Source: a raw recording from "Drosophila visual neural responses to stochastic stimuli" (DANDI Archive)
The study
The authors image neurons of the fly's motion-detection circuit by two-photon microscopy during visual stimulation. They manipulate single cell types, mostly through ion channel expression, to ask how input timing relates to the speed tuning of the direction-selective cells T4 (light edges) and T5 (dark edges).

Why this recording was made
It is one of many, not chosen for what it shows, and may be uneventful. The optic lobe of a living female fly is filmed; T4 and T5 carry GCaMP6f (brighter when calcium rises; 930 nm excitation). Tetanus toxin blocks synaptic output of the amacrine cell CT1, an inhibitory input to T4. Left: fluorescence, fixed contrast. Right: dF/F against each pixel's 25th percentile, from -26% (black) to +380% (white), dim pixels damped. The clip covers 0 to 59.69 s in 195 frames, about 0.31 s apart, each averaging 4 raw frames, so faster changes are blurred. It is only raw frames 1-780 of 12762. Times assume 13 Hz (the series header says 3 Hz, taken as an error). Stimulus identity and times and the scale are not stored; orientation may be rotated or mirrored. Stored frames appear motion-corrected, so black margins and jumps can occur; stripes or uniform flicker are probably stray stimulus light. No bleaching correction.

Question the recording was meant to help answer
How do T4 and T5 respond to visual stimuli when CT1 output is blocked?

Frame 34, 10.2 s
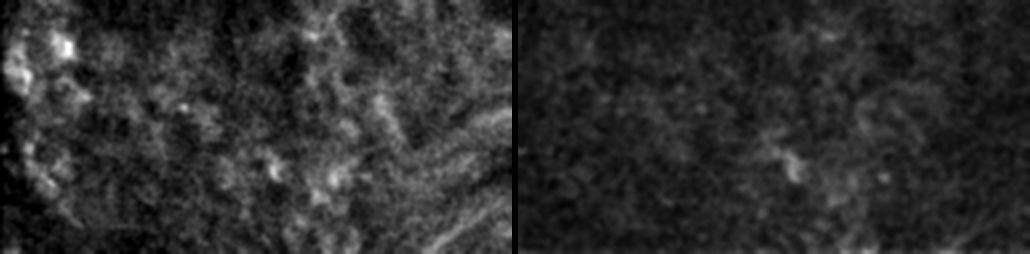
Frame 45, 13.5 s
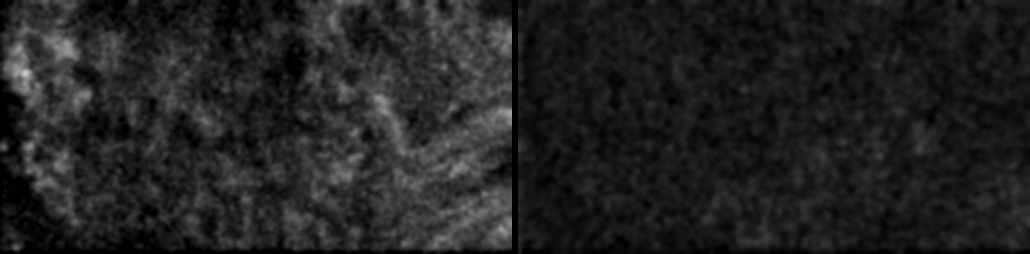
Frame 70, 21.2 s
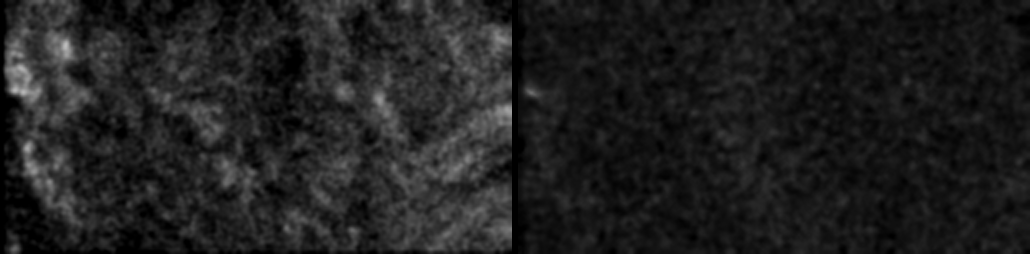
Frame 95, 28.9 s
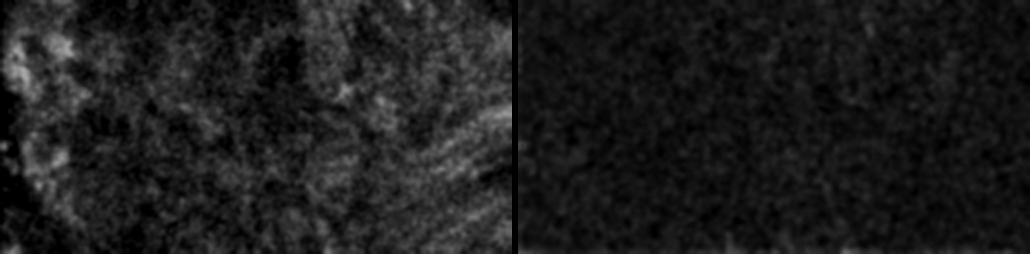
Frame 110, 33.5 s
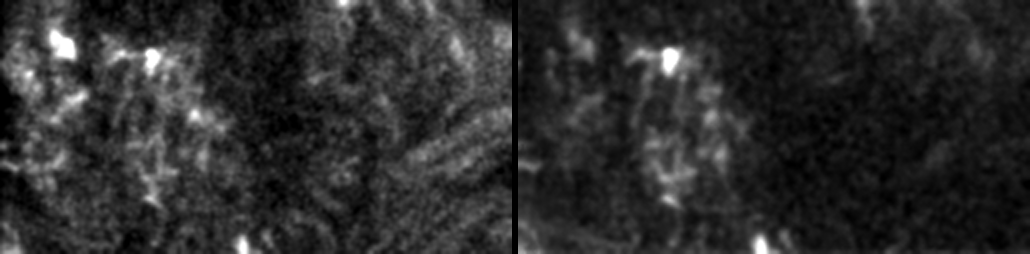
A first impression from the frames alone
One bouton-like punctum and the oblique neurite beside it respond in three successive cycles about 24 s apart. Seen: a small punctum just beside the bands is active at about 10-12 s (clear at 11.7 s), again at 36.3 s, and is rising at 59.7 s when the clip stops. Its position relative to the oblique neurite is the same each time. The oblique neurite is conspicuous in the fluorescence at all three times, though with little dF/F at 59.7 s. The notes treated these as separate events. The spacing of about 24.6 and 23.4 s matches the spacing of the near-silent spells. The one control fly mentioned in the summary was strongest near 11, 36 and 59 s, which are almost the same clock times. Inference: this small process is driven by a fixed part of a repeating stimulus that starts in phase with the recording in different flies. That would make it a usable marker of stimulus phase although no stimulus times are stored.

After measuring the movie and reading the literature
Tiny fly-eye spot flickers without clear cycle
One tiny spot in the fly's motion-sensing tissue lights up at about 11, 36 and 60 seconds, but three of its six active spells have no partner a cycle away; the tissue as a whole rises and falls in step with three of five other flies, most simply because of a repeating visual stimulus of about 24 seconds.

T4 and T5 cells signal with calcium when edges move across their part of the visual field, so a repeated stimulus should light the same processes again. The first reader proposed that one bouton-like spot and the neurite beside it do this every 24 s or so, and could mark stimulus phase. The deciding tests, folding the full recording and comparing with the stimulus log, could not be run.

The spot is real and the same each time: peaks fall within about 3 pixels at 11.1, 11.7, 36.3 and 59.7 s, with image shifts under 2 pixels. But three of its six active spells (6.5, 14.8 and 42.8 s) have no partner a cycle away. Its autocorrelation near 24 s is no higher than zero, below 93% of 204 other puncta, although the same measure gives 0.60 for a synthetic locked train. Two of 204 puncta show a triple at this spacing, so one chosen by eye says little.

The neurite fares better than I first reported. Its local signal recurs strongly at about 25.5 s (0.68, none of 4000 surrogates as high). Removing the whole-field signal leaves 0.11 to 0.25, which is not significant, and at 59.7 s it is barely above baseline. It follows the field in two cycles; nothing more is shown.

The wider inference is partly right. This fly's field trace is not significantly periodic alone (p 0.16), yet it rises in step with three of five other flies: another CT1-block fly, an Mi1 control and a Tm3 slowpoke fly. Its image patterns also recur most at 23 to 25.5 s, as in four of the others, weakly in one. One other fly is about 11 s out of step and one shows no cycle. Dim regions follow the field partly, so some stray light or out-of-focus glow is possible, but uniform light would not make spatial patterns recur.

Could processing cause this? Averaging four raw frames blurs brief events and may make one-frame spells of several; the 25th-percentile baseline scales dF/F; the excerpt holds only 2.5 cycles and cuts the third event at its last frame. None would align separate flies, but the excerpt could make three irregular events look periodic.

A repeating stimulus as the cause is inferred. The source paper could not be opened. The nearest opened paper reports that T4/T5 recordings always began with moving edges to find cells, which would align flies this way.

Conclusion: ordinary stimulus-driven activity. The spot is not a usable phase marker on this evidence. No effect of blocking CT1 was tested.

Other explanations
1. Punctum is a true phase marker with variable gain (0.12). For: three events near 24 s spacing at one place. Against: three of six spells unpartnered; autocorrelation at most 0.00 where a synthetic train gives 0.60.
2. Irregular activity, sampled by eye (0.55 for the punctum's three times; the rest is population-driven activity or rival 1). For: pairs in 13-15% of puncta, spells without partner. Against: triples are rare, 2 of 204.
3. Neurite locked beyond the population (0.2). For: raw 0.65-0.68. Against: 0.11-0.25 after regression, p 0.12-0.36, and no clear third event. Regression may also remove true locking, so this is not excluded.
4. Bleed from the arbor at 34.8-35.1 s (under 0.1): punctum DoG z is -1.6 and -0.4 then.
5. Motion or registration (under 0.05): shifts at most 1.9 px.
6. Stray stimulus light in the population trace (0.15 as a contributor). Against my earlier dismissal: dim regions correlate with the population (r 0.22, 0.50, 0.58) with swings of 16-30 against 37 units, possibly out-of-focus tissue. Their 24 s autocorrelation is low (0.15-0.21), and uniform light would not make spatial patterns recur.
7. Intrinsic rhythm (under 0.05): would not align three other flies.

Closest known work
Nearest opened: PMC13211874 (passages). T4/T5 recordings always started with ON and OFF edges moving in four directions for automated ROI selection; later stimuli were pseudo-randomised. Same: cell types, calcium imaging, a fixed opening stimulus that would align flies. Differs: C2/C3 study, no 24 s period given. Left as new: only the 24 s value in these files, a protocol detail.
PMC5047565 (passages): 15 s still, 4 s moving, 20 s still; T4/T5 terminals respond during motion. Differs: GCaMP5, no CT1 block, other timing.
PMC5582866 (passages): repeated flicker and gratings in T4/T5. Differs: no toxin, no single-process recurrence reported in passages read.
PMC8371135 (passages): only stimulus set-up read; no matching cycle found.
PMC9474608: source paper, could not be opened.

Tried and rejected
Raw-disk autocorrelation of the punctum as proof (0.45): rejected, gone with background subtraction or regression. 'Neurite has no recurrence': withdrawn, it recurs but not beyond the population. One phase for all flies: rejected, 2 of 5 out. Another punctum at (54,41), active near 9.5-11.4, 33.2-34.5 and 58.2-58.5 s, scores 0.50 (regressed 0.45, p 0.0015 uncorrected), but was picked from 204 and would not survive correction. Not run: folding all 12762 raw frames or comparing with the stimulus scripts; only frames 1-780 and no log are supplied.

